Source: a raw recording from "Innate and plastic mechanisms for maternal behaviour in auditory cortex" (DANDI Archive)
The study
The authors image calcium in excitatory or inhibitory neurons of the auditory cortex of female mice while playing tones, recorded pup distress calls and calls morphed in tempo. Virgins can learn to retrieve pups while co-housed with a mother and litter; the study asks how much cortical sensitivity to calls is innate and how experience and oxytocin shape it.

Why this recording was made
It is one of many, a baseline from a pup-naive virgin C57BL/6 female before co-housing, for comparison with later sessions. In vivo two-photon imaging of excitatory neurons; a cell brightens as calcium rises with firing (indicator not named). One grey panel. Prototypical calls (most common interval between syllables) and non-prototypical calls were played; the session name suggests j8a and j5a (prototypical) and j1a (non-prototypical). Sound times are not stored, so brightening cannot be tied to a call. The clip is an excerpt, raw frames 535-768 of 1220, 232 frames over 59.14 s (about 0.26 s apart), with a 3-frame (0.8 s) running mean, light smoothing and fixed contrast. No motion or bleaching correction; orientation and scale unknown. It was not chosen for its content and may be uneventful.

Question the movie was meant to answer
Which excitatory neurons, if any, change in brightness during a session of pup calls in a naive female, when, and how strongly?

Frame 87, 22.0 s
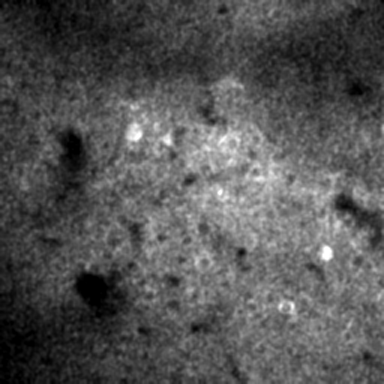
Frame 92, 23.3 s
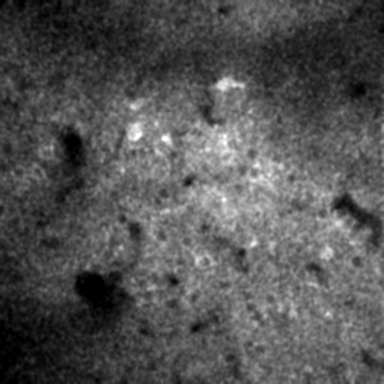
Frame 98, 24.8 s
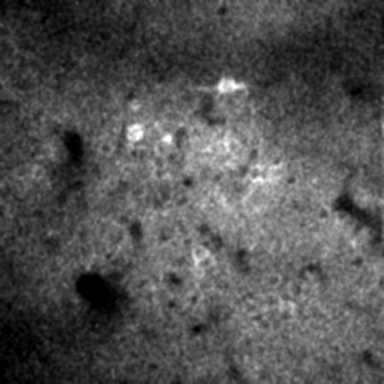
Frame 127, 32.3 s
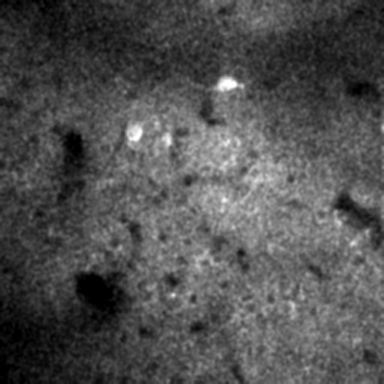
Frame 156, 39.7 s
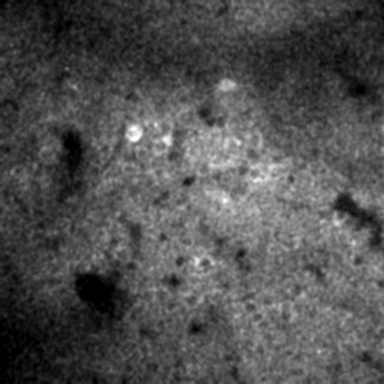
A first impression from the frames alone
One cell fires in a train of pulses two to three and a half seconds apart while most of the field stays quiet. Seen: from 24.6 s its calcium stays raised but peaks near 25.3, 27.9, 30.5, 32.5, 35.3, 38.9 and 41.2 s, with clear dips such as 26.9, 29.4 and 34.3 s. Established: calcium clears over about a second, so each rebound needs new entry. Inference: the cell may follow a repeated sound, an internal rhythm (arousal, breathing-linked or slow network state) or its own bursting, or it may be unhealthy. A call-locked cell in a pup-naive female would bear directly on the study's question, but the intervals are uneven and there are only about seven.

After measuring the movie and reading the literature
One hearing-cortex cell pulses about every 2.7 seconds
In a mouse that had never met pups, one auditory-cortex nerve cell gave about ten fairly evenly spaced calcium pulses over 24 seconds, the strongest such spacing among 339 bright spots in six recordings, but the same cell pulsed unevenly in another recording and the cause is untested.

What could not be tested comes first. The sound times are not stored and the source paper could not be opened, so whether this cell follows calls, or fires without them, is untested. The one other recording of the same cell does not show the rhythm.

What is seen is one cell and one train. Its soma and processes brighten together and dim between pulses. Seven peaks from 22.5 to 41.2 s stand 7-24 times above noise, matching the reader's times except that 32.5 s is a shoulder. Subpixel shifts, sharpness, a steady neighbour and the never-saturated pixels do not explain it. The surrounding ring co-varies (r 0.52) and was subtracted.

How regular is it? After removing an assumed 1.8 s decay, ten rises from 22.3 to 46.3 s have nine intervals of 2.3-3.3 s, mean 2.67 s, CV 0.14. This rests on small rises: if only the large ones are kept CV is 0.37-0.39, if a small rise at 47.6 s is added it is 0.22, and over the whole clip it is 0.65-0.71. On the whole-clip index the cell ranks first of 339 bright spots, 0.51 against a next value of 0.29; over its best 22 s it is first by less, 0.76 against 0.67. Some spots are dendrites or moving, and the cell, window and index were chosen after seeing the train.

Repeat: 0 of 5 other movies. The same cell in 15981161 pulses strongly but unevenly, index 0.07. A clean train would have survived that movie's 5-frame averaging, though one mixed with other pulses might not.

Could processing make it? The 3-frame mean blurs events and enforces some spacing. Simulated irregular trains given the same blur rarely reach the index: none of 1,500 with a 0.5 s refractory time, 2.5% with 1.8 s. Averaging alone is unlikely to produce it; averaging plus a refractory neuron could now and then. The excerpt is 234 of 1,220 frames, so how typical this is remains unknown, and the single plane cannot show input cells.

I favour ordinary refractory bursting in a highly active neuron (0.55), over chance (0.2) and a repeated sound (0.15). The nearest paper opened reports a few very active cells among quiet ones in auditory cortex; what is added is one semi-regular 24 s episode. The full raw frames with the stimulus log would settle it.

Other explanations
1. Chance regularity in irregular bursts (about 0.2). For: post-hoc cell, window and index; CV rises to 0.37-0.39 when small rises are dropped; the fitted whole-clip grid was not significant, p 0.10; first half and second half differ (0.33 at 2.56 s, 0.16 at 5.12 s). Against: top of 339 spots.
2. Response to a sound repeated at a fixed interval (about 0.15). For: mean 2.67 s, linear-fit residual SD 0.31 s. Against: intervals vary by a second, it stops, 1 of 339 spots shows it, and no shared phase with 15981161, though that session used other calls and may have used another schedule. Not excluded.
3. Slow brain-state or body rhythm (about 0.05). Against: no matching field rhythm. The ring correlation of 0.52 is partly for it, or is out-of-focus light from the cell. No breathing or movement record.
4. Unhealthy or over-expressing cell (about 0.05). For: irregular shape. Against: returns to dim baseline. Untested by histology.
5. Display, shift, focus or illumination artefact (under 0.01).

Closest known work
Nearest opened: PMC2214813 (passages), awake rat auditory cortex: about 16% of cells give half of spontaneous spikes; sounds evoke sustained or transient firing. Same: a highly active cell in a quieter field. Differs: electrical, rat, no seconds-scale train in the passages read. What is left as new: one 24 s episode of 2.3-3.3 s spacing in one cell.
PMC6968873 (passages): spontaneous two-photon activity in mouse auditory cortex; networks, no rhythmic cell in passages read.
PMC8387235 (passages): virgin auditory-cortex call responses rise on co-housing; no such train in passages read.
PMC13321355 (passages): pup-call c-Fos maps; no time course.
PMC5604087 (search abstract only): large interictal-like events in GCaMP6 lines; population events, unlike one cell.
PMC3693071 (search abstract only): irregular pyramidal bursts on sparse background, awake rat prefrontal cortex.

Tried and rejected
Shift, saturation, sharpness, field brightness as causes. Shared 10-, 20-, 40-, 50- and 100-frame grids across the two baseline movies: main R 0.33 at 10 frames and 0.43 at 10.5, 15981161 0.07 and 0.10, so none shared. First rhythm statistic: 19 of 339 spots matched or beat the cell, mostly in rec_15980846 where broad shoulders inflate it; replaced by a peak-minus-trough index chosen after that. Jitter surrogates gave p under 0.001 but also p 0.007 for the irregular 15981168 cell, so discounted. Injected pulses on the 15981161 trace were not recovered, so a rhythm mixed with its own activity there could be missed; clean simulated trains are recovered. Percentiles of the local index failed, so only its rank is used. The 339 spots include dendrites and motion-affected spots (141 from rec_15980846), not 339 cells. A check was a syntax error.

